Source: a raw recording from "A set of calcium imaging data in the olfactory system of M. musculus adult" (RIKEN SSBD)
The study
In vivo two-photon GCaMP imaging (variant not recorded) in living adult mice, at several levels of the olfactory system, comparing activity during nasal airflow (natural breathing, artificial sniffing or continuous flow) and during odors at several dilutions.

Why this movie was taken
It is one trial of many, showing mitral/tufted cells of the olfactory bulb (dendrites in glomeruli, inferred). Odor: amyl acetate 1:100000, with continuous nasal airflow in place of sniff pulses (both inferred from file labels); the odor itself may be pulsed. A companion trial used periodic airflow. Both panels show the same 509 x 24 µm strip. Top, gray: fluorescence, lightly smoothed. Bottom: dF/F against the mean of 41-46 s (4 µm blur): black no change, red +30%, yellow +80%, white +150% or more, blue -25%, cyan -50%. The 188 frames, 0.106 s apart, each average 3 scans and cover 41.0 to 60.8 s of a 315 s recording. Odor times were not recorded; the first of six presentations is estimated to start at about 48 s. There is no motion or bleaching correction, and detector offset was not subtracted. The narrow strip limits what can be seen. The trial was not chosen for its content and may be uneventful.

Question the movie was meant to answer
Does fluorescence in this strip change around the estimated odor time under continuous airflow, and if so where and when?

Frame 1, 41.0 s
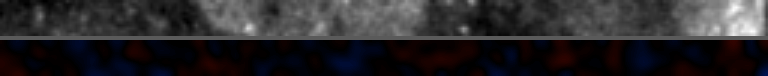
Mitral and tufted cells, the output neurons of the olfactory bulb, are at rest here as far as this strip can show. The GCaMP signal probably comes from their dendritic tufts in glomeruli, where sensory axons carrying the same odorant receptor release glutamate onto them. Calcium entering during depolarization and spiking brightens the sensor, while periglomerular and granule cell inhibition shapes how large and long each response is. Sniffing normally delivers odor in pulses and, in other work, airflow alone can drive mechanosensitive sensory neurons. Continuous flow removes that rhythm, so the trial asks whether dilute amyl acetate still excites or suppresses these dendrites.

Resting fluorescence divides the tissue into a broad bright territory about 150 µm long, a shorter and brighter one at one end, and dimmer stretches between. These are plausibly one or more glomeruli and the sparser tissue around them, although resting brightness reflects sensor expression and depth as well as calcium. Small, weak rises and falls are mixed across bright and dim regions alike and follow no glomerular outline, as expected from detection noise. This frame also lies within the 41-46 s reference period, about 7 s before the estimated odor, so its near-zero change does not mean the cells are silent; steady firing would be absorbed into the baseline.

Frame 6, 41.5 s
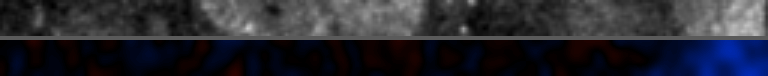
The mitral and tufted dendrites in the bright territory at one end of the strip probably went through a brief burst of shared activity that is now over. Their GCaMP signal rose together within about 0.1 s, to about 8% above the reference on average and 12% in the brightest part, held for another 0.1 s, then fell over about 0.3 s to roughly 12% below it by 41.5 s. So this territory was not at rest, as the first note suggested. Its reference mean probably includes such bursts, and the dip may be a quiet gap between them rather than active inhibition. A fall spread over 0.3 s is slow enough for calcium to be cleared and a fast GCaMP to follow it.

A dimmer neighbouring patch rose by about 5% alongside it and faded to about baseline, while the broad central territory stayed within 1% of its mean. That selectivity fits glomerulus-specific drive, such as spontaneous tufted-cell bursting or input from airflow. A local focus shift remains possible, though small bright spots elsewhere stay in place. The estimated odor is still more than 6 s away.

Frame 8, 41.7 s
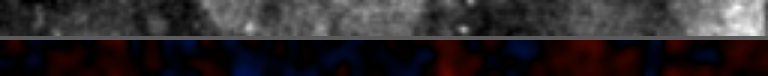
The mitral and tufted dendrites in the bright end territory return to their reference level faster than they left it. Their GCaMP signal climbs from about 12% below the mean at 41.5 s to about 2% above it by 41.6 s, and stays there at 41.7 s without a clear overshoot. If this is calcium, the dendrites probably resumed shared firing after a lull of only 0.1-0.2 s. The dimmer neighbouring patch also sits about 3-4% above its mean in both frames, which hints at common input but is close to the noise. The broad central territory shows no coherent change.

A slow fall and a quick rise are what a calcium sensor would report when firing pauses and then restarts, because calcium enters faster than it is cleared. A local focus shift from heartbeat or breathing cannot be excluded from one cycle. Repeated swings at a steady pulse or breathing rhythm would strengthen that explanation, although rhythmic firing could also follow breathing. Nothing here can be attributed to odor.

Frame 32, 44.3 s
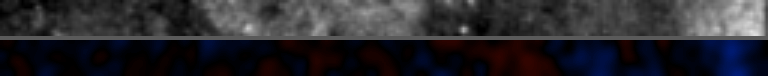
The mitral and tufted dendrites in the bright end territory fluctuate repeatedly without odor, so the earlier swing was not a one-off. Their GCaMP signal sinks to about 11% below the mean at 42.3-42.4 s, jumps to 11% above it at 42.6 s, returns near zero by 43.0 s, peaks again at 13% at 43.5 s, and falls to about 9% below at 44.2 s. The two peaks are equally strong and about 0.9 s apart, each rising within 0.1-0.3 s and fading more slowly. This is plausibly recurring spontaneous or airflow-driven bursting within one glomerulus, but the uneven spacing does not establish a breathing or pulse rhythm.

The dimmer neighbour stays within about 4% of its mean and does not follow these peaks, which weakens my earlier hint of common input. The central territory varies by no more than about 2%, and small bright spots elsewhere keep their place and sharpness. A field-wide focus shift is therefore unlikely, though local tissue pulsation is not excluded. Any later odor response here must exceed these swings.

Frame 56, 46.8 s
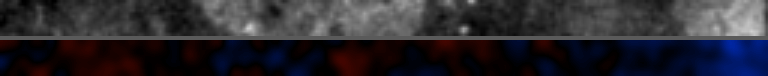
The mitral and tufted dendrites in the bright end territory go through another shared burst. Their GCaMP signal stays mostly below the mean from 44.8 s, about 8% low at 45.3 s, then jumps to about 13% above it across the whole territory at 45.9 s. It is back at the mean by 46.1 s and about 6% below by 46.2 s, recovers to roughly zero at 46.4-46.6 s, and sinks again to about 9% below at 46.8 s. A rise within 0.1 s and a fall over 0.2-0.3 s fit a spontaneous or airflow-driven burst followed by calcium clearance. The final low is a separate dip, not the end of one long decline. Local tissue movement could still contribute.

The dimmer neighbour makes its own rise of about 6-7% at 45.7-45.8 s, just before the end territory brightens, and is near its mean by the peak's end. This could be shared input arriving at slightly different times or coincidence. The central territory's rise of about 3% at 45.6 s does not last and is probably noise. The 46.8 s dip precedes the estimated odor by about 1 s, so it is not evidence of odor-driven inhibition.

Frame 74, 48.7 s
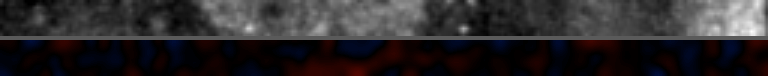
The mitral and tufted dendrites of the end territory and its dimmer neighbour both stay active, but out of step. The end territory bursts twice, its GCaMP signal reaching about 11% above the mean at 47.2 s and 8% at 47.9 s, with a dip to about 8% below between them and lows of 5-7% at 48.1-48.4 s before it recovers by 48.7 s. The neighbour rises about 6-7% at 47.5 and 47.7-47.8 s, partly while the end territory is low, is back at its mean by 48.0 s, and rises briefly again by about 5% at 48.3 s. This mismatch suggests two glomeruli with separate inputs, and makes scattered light a poor explanation for the neighbour's rises. Inhibition between them is possible, but so few cycles cannot show it.

The central territory drifts up by at most about 3%, at 47.1 and 48.0-48.1 s, and is within 1-2% of its mean at 48.6-48.7 s.

The estimated odor time has now passed without a sustained response. The neighbour's rises began before it and faded quickly, so spontaneous or airflow-driven activity is likelier than odor, although the timing is uncertain and odor may not yet have reached the epithelium.

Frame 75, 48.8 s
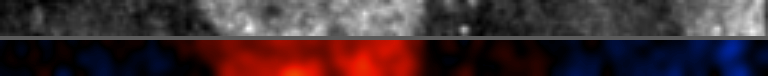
The mitral and tufted dendrites of the broad central territory, near their mean until now, switch on together. Between 48.7 and 48.8 s their GCaMP signal jumps from about 1% to 21% above the mean on average, 15-25% over most of the territory and about 30% in spots, and fills it to its resting outline. Tissue on either side barely changes and the small bright spot just outside stays put, so a focus shift is unlikely. Such a confined, simultaneous rise fits sensory axons beginning to release glutamate onto one large glomerulus, or two adjoining ones, probably recruiting tufted and mitral cells together. The territory is about 150 µm across, wide for a single mouse glomerulus, whose median effective diameter is about 78 µm (PMC12686850). Coming about 0.8 s after the estimated onset, the rise is the first good candidate for an amyl acetate response, though a spontaneous burst is not yet excluded.

The end territory slips to about 6% below its mean, 10% in its core, with a smaller dip in its neighbour. Inhibition through interneurons is possible, but equally deep lows occurred before odor.

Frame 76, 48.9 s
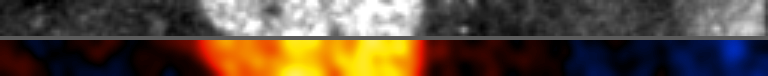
The mitral and tufted dendrites of the central territory are still loading calcium, and faster than at the start. In 0.1 s their average GCaMP signal climbs from about 21% to 67% above the mean, 50-80% over most of the territory, already far beyond any swing seen before the estimated odor. This strengthens the case for an amyl acetate response. Sensory axons are probably still driving the dendrites, with recurrent excitation among cells of the same glomerulus perhaps adding to the climb, although sensor binding also lags calcium.

The strong rise stays within the resting outline, as expected from one glomerulus, or adjoining ones responding together; tissue beyond the edge gains only about 3-5%. One side reaches about 75% and the other about 55%, perhaps because fewer responsive dendrites lie in the imaging plane there.

The end territory and its neighbour remain modestly low but barely sink further as the central signal triples, which gives no added support to lateral inhibition.

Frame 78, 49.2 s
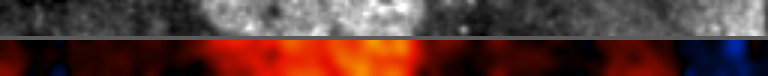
The mitral and tufted dendrites of the central territory have passed the peak of their burst, and calcium is already being cleared. Their average GCaMP signal peaks at about 67% at 48.9 s, slips to 60% at 49.0 s, mostly on the weaker side, then falls to 36% by 49.2 s. Losing around 40% of the rise in roughly 0.1 s is within reach of a fast sensor (purified GCaMP6f halves in about 63 ms at 37 °C, PMC5138832), so the shared firing has probably dropped sharply. Periglomerular inhibition of the dendrites or of sensory axon terminals could end it, as could a brief sensory input. The outline holds still, which argues against a focus shift. Such brevity under continuous airflow keeps a spontaneous burst possible; a second burst or a lasting plateau would favour odor.

The surrounding tissue now follows, later and much more weakly. The dim stretch beside the centre rises to about 7% at 49.0 s and is still 6% up at 49.2 s, well above its pre-odor noise, and the side of the dimmer neighbour nearest the end territory reaches about 12%, more than in any pre-odor rise. Dendrites with sparser or later odor input could do this, as could diffuse out-of-plane signal. The end territory stays about 5% low and does not join.

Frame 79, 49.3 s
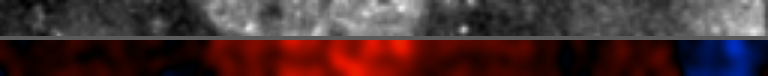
The mitral and tufted dendrites of the central territory have largely stopped firing together, and calcium is still leaving them. In about 0.1 s their average GCaMP signal halves from 36% to 18% above the mean, leaving about 13% on the weaker side and 22% on the stronger. Both sides shrink by the same proportion, which fits one shared shutoff with fewer responsive dendrites in the plane on the weaker side, though adjoining glomeruli could share it too. The whole event has lasted only about 0.5 s, so steady airflow did not hold these cells active. Brief odor arrival, local inhibition or a self-limiting spontaneous burst could each explain that.

The dim stretch beside the centre still holds about 7% and the neighbour about 5%, so their weak, late rises outlast the central peak. The end territory sinks a little, to about 9% below its mean, and does not rebound as the centre quiets. This gives no support to inhibition that tracks central firing, although slow GABA action could outlast it.

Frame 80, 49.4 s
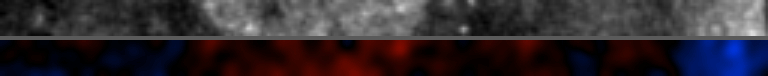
The mitral and tufted dendrites of the central territory are nearly back to their resting calcium. Their average GCaMP signal drops to about a third of what remained in 0.1 s, from 18% to 6% above the mean, with about 12% in the strongest patches; one small spot near zero is within the noise. Losing half or more at each of the last two steps, without a plateau or second rise, suggests shared firing has largely stopped and that what remains is calcium extrusion and sensor unbinding. A brief odor response remains likely given its size and timing, but neither steady flow nor any lingering odor is holding these cells active.

This decay also shows that the sensor can dim quickly here, fast enough to follow the end territory's slower fall at 41.2-41.5 s.

The end territory sinks further, to about 12% below its mean and 16% in its core, showing no release as central activity fades. The low matches its deepest pre-odor ones. The neighbour and the dim stretch beside the centre are back within a few percent of their means.

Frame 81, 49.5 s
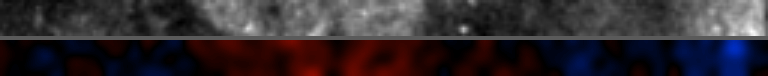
The mitral and tufted dendrites of the central territory keep a small calcium excess instead of finishing their return to rest. The GCaMP signal had been losing half or more at each step, but it now stays at about 7% above the mean, between 3 and 12% across the territory. This residue still ends close to the resting outline. The fast decay has therefore stalled. The tail could be slow clearance of calcium from thicker dendrites, or weak continued firing under residual odor; one frame cannot separate these.

The end territory begins an uneven recovery, from about 12% to 8% below its mean: its outermost part comes back to about 4% below, while a core beside it remains about 12% low. The neighbour slips to about 2% below its mean, within its usual fluctuations. Because the dip is lifting mainly in part of the end territory, a uniform release from inhibition is not evident, and spontaneous fluctuation or local movement remains possible.

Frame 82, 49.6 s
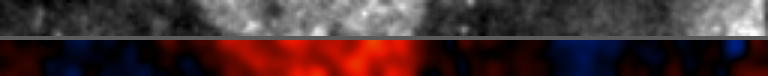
The mitral and tufted dendrites of the central territory fire together again. In 0.1 s their average GCaMP signal climbs from about 7% to 22% above the mean, about 17% on the weaker side and 26% on the stronger, again filling the resting outline. The stalled decay at 49.5 s was therefore probably the start of this burst rather than slow calcium clearance.

This second burst, about 0.7 s after the first began, strengthens the case for an amyl acetate response, since no such event came before the estimated odor. Its cause is open: sensory drive may have outlasted the first burst, with inhibition or intrinsic tufted-cell bursting breaking it into pulses, or the odor may arrive in pulses. Two bursts cannot establish a rhythm.

The end territory has returned to its mean, with only a small core still slightly low, just as the centre reactivates. That argues against simple inhibition by central firing. Part of the neighbour dips about 5%, within its usual fluctuations.

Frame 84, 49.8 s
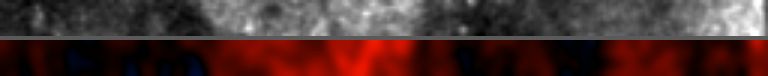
The mitral and tufted dendrites of the central territory are already leaving their second burst, which was weaker than the first. Their average GCaMP signal peaks at 49.7 s at about 27% above the mean, 20% on the weaker side and 33% on the stronger, against 67% in the first burst, then slips to 18% by 49.8 s. Both sides lose about a third, so this decline looks shared rather than starting on the weaker side. The smaller peak could reflect fading odor drive, adaptation of the sensory axons or inhibition left over from the first burst. A single pair of bursts cannot separate these.

The half of the neighbour nearest the end territory climbs to about 12% above its mean just after the central peak, as it did at 49.2 s. These are its two highest values so far, each 0.1-0.2 s behind a central burst, so delayed, weak odor drive is as plausible as release from lateral inhibition. The dim stretch beside the centre again gains about 4-5%. The end territory also swings up, to about 7% on average and 13% at its outer edge, within its pre-odor range.

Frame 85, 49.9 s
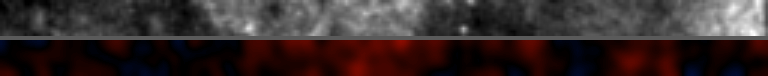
The mitral and tufted dendrites of the central territory have mostly ended their second burst. In about 0.1 s their average GCaMP signal falls by about two thirds, from 18% above the mean to 6%, with about 9% left on the stronger side and 3% on the weaker, whose outer margin is already lost in the noise. This decay is about as fast as the first burst's, although the peak was lower, so calcium extrusion and sensor unbinding probably set its pace once shared firing stops. The whole second event lasted only about 0.3-0.4 s, compared with roughly 0.5 s for the first, which fits weakening or more quickly curtailed drive. The first burst also faded to a similar residue before the dendrites fired again, so this need not be the end of the response.

The neighbour falls back with the centre, keeping about 7% in the half nearest the end territory, so the idea of release from lateral inhibition gains no support; a shared or delayed drive fits better. The end territory is back near its mean.

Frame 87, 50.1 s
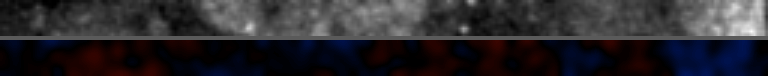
The mitral and tufted dendrites of the central territory have now shut off fully after their second burst. Their average GCaMP signal drops from about 6% above the mean to zero by 50.0 s and is within 1-2% of it at 50.1 s, on both sides. Unlike the first burst, this one leaves no residue. Calcium can therefore clear completely within about 0.3 s of the peak, which supports reading the 49.5 s residue as continued or renewed drive rather than slow clearance. No undershoot stands out from the noise. Excitation has at least paused; whether the odor response is over remains open.

The end territory falls from its 49.8 s upswing to about 5% below its mean at 50.1 s, declining together with the centre rather than opposite to it. That timing further weakens direct inhibition by central firing, and the low is smaller than its pre-odor ones. The neighbour fades to about its mean, again showing no rebound.

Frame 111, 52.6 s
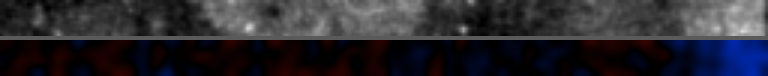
The mitral and tufted dendrites of the central territory stay near rest, and shared firing at the strength of the first two bursts does not resume. From about 50.6 s their GCaMP signal instead carries a faint excess of 2-5%, clearest on the stronger side around 51.1-51.4 s, where it reaches 6-7%, and down to about 1% by 52.6 s. It is small but lasts nearly 2 s, stands above the noise, and is absent from the dim tissue alongside. Weak lingering drive is possible.

The end territory is the more persistently changed. It keeps fluctuating, down to about 10-11% below its mean at 50.5, 51.0, 52.0 and 52.6 s and back to just below the mean at 51.2 and 52.4 s, but no upswing rises above the mean, unlike before odor. Odor-driven inhibition or lost airflow drive could keep its bursts down, but single lows this deep began before the estimated odor, and local drift or bleaching could contribute.

The neighbour dips about 4% at 51.0-51.1 s with the end territory and rises about 5% at 51.4 s, within its usual fluctuations.

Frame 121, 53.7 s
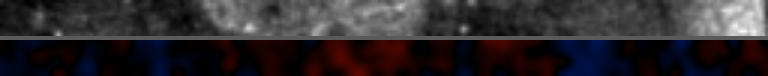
The mitral and tufted dendrites of the end territory resume their shared upswings with the largest swing so far, so they were not held down for good. Their GCaMP signal sinks to about 15% below the mean at 52.7 s, passes it by 53.0 s, peaks about 17% above it at 53.1 s, and settles back near it by 53.7 s. The rise is as fast as the pre-odor bursts and slightly larger, so the low I stressed at 52.6 s was a lull, not bleaching or steady drift. The stretch without any upswing above the mean, from about 49.9 to 52.8 s, lasted nearly 3 s, far longer than the pre-odor gaps of about 1 s. Temporary odor-driven suppression followed by rebound remains possible, as do chance and local movement.

The neighbour dips about 3-6% at 52.9-53.2 s and stays low while the end territory peaks, again pointing to separate inputs.

The central territory's weak excess returns from 53.2 s at about 3-4%, 5-7% on the stronger side by 53.5-53.6 s. Its persistence hints at low-level renewed drive, possibly residual odor, but it is far below either burst.

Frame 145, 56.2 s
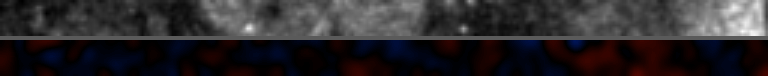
The mitral and tufted dendrites of the central territory lose the weak calcium excess they had carried since about 53.2 s, without firing another burst. Their GCaMP signal is about 3-4% above the mean across nearly the whole territory at 53.9-54.1 s and about 3% at 54.6 s, wavers between 0 and 3% through 55.9 s, mostly on the stronger side, and is at the mean by 56.2 s. Averaged over seconds this exceeds the reference-period noise, and filling the resting outline on both sides makes it more credible. Low-rate firing under fading residual odor could produce it, as could spontaneous activity; its disappearance argues against a lasting plateau under steady flow.

The end territory keeps swinging, but modestly: about 5% low at 54.1 and 54.5 s, 5-6% raised at 54.6 and 55.1 s, and 8% low at 55.5 and 55.9 s. Its neighbour rises about 8% at 53.9 s with the end territory near its mean, and about 5% at 55.8 s with it slightly low. That mismatch favours loosely independent inputs over steady mutual inhibition.

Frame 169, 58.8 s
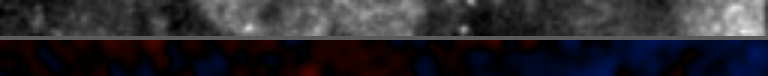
The mitral and tufted dendrites of the end territory keep bursting weakly, now at fairly even intervals, while the central territory shows only weak, intermittent activity. The end territory's GCaMP signal rises at 56.4, 57.0, 57.5 and 58.1 s, about 0.5-0.6 s apart, reaching 4-6% above its mean in all but the third, which only returns to it. Between these it falls 8-9% below at 56.6, 57.3-57.4 and 57.8 s, and again at 58.5 s. Such spacing could reflect breathing or a pacing by tufted cells, but the earlier swings were less regular and four cycles are few.

The central territory is at its mean at 56.6-56.8 s, carries about 2-3% at 57.5-57.7 s, slightly more on the stronger side, is back at zero by 58.4 s, and returns faintly at 58.7 s. Because this comes back about 9-10 s after the estimated odor onset, I gave residual odor too much weight for the similar excess at 53.7 s. Low-rate spontaneous or airflow-driven firing is at least as likely, and noise is not excluded.

The neighbour is raised about 4-6% at 57.7-57.8 s, while the end territory is at its lowest, but both are low at 58.6-58.8 s. No fixed relation between them, inhibitory or shared, is evident.

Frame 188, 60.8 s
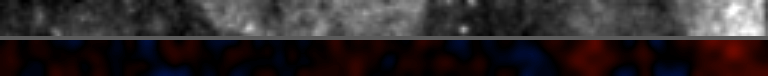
The mitral and tufted dendrites of the end territory make two more wide swings, while the central territory stays quiet. Their GCaMP signal is about 12-13% low at 59.2-59.3 s, 10% above the mean at 59.7 s, about 12% low again at 60.2 s, near zero by 60.4 s and 7% raised at 60.8 s. These are smaller than the swing at 52.7-53.1 s. Lows this deep some 11-12 s after the estimated onset show that depth alone does not mark odor-driven suppression, although no lull since has lasted as long as the one at 49.9-52.8 s. Spontaneous or airflow-driven bursting with pauses remains likely. The territory dims in proportion to its resting brightness without sliding sideways, which fits calcium loss better than lateral movement; a slight focus change is not excluded.

The neighbour is low, about 4-7%, at 58.9-59.2 s and rises about 6% at 60.4 s, only loosely matched to the end territory.

The central territory stays within a few percent of its original mean, so bleaching is minor there. Its two bursts at 48.8-50.0 s remain this trial's only convincing candidate for an amyl acetate response: confined, brief and not sustained by steady flow. A single presentation cannot prove that odor caused them.

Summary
Mitral and tufted cells receive glutamate from sensory axons in glomeruli, where local interneurons limit their firing; GCaMP reports the resulting calcium in their dendrites. In this strip, three dendritic territories, probably separate glomeruli, behaved differently.

The broad central territory stayed within about 3% of its mean until 48.7 s. Its dendrites then brightened together at 48.8 s, averaged 67% above the mean at the 48.9 s peak (50-80% over most of the territory), and fell to a 6-7% residue by 49.4-49.5 s. A second burst began at 49.6 s, averaged 27% at 49.7 s, and was gone by 50.0 s. An excess of only 2-5% lingered on and off until about 56 s.

The bright end territory swung between about 15% below and 17% above its mean throughout, beginning well before the estimated odor. Its dimmer neighbour made smaller changes, only loosely matched to it, but rose about 12% just after each central burst. The central bursts fit brief sensory drive, probably cut short by inhibition or by the input ending, but this movie shows neither mechanism directly.

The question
Largely answered. Fluorescence clearly changes near the estimated odor time: the central territory, about 150 µm long, brightens in two bursts between 48.8 and 50.0 s, starting about 0.8 s after the estimate. The frames at 48.8-49.0 and 49.6-49.7 s show this best, with 49.4 s showing the first decay and 50.1 s the return to baseline. The change is confined to the territory's resting outline, apart from a 4-8% rise nearby, and far exceeds every earlier swing. In the companion trial with periodic airflow, the same territory also brightens twice at nearly the same times, averaging about 112% at 49.0 s and 74% at 49.8 s. An amyl acetate response is therefore very likely, although odor timing was not recorded and only one presentation per trial is covered. The end territory's lows are no deeper than those before odor or at 60.2 s, but its nearly 3 s without an upswing above the mean (49.9-52.8 s) is the longest in the movie. Odor-driven suppression is possible, not shown.

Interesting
1. The central dendrites fired in two bursts about 0.7 s apart despite inferred steady flow. Inhibition or intrinsic bursting may break up the drive, or odor delivery may be pulsed. The companion trial's similar pair follows its sniffs, which cannot explain the pair here if the flow was truly steady. The double burst is clear, its cause unknown. Test: record odor concentration, airflow and breathing, compare all six presentations with blanks, and block GABA receptors locally.

2. The end territory kept swinging irregularly and largely independently of the centre. In the companion trial it rises and falls about 20% roughly every 0.6 s, matching the inferred sniffs, and varies more than twice as much, so its cells are probably driven by airflow; in other work these cells also lock to the sniff rhythm without odor (PMC7378796). Steady flow removes that rhythm and leaves probably spontaneous or flow-driven bursting. Confidence is moderate to high, because local focus changes were not excluded. Test: stop the airflow, record heartbeat and breathing, and co-express a calcium-insensitive red marker.

3. The central territory's weaker side peaked lower in both bursts, but after the first peak both sides decayed in nearly the same proportion. The side may hold fewer responsive dendrites in the plane, or a second glomerulus; 150 µm is wide for one (median effective diameter about 78 µm, PMC12686850). Confidence is low to moderate. Test: image a wider volume at several odor dilutions, and compare normalized decay times on the two sides.

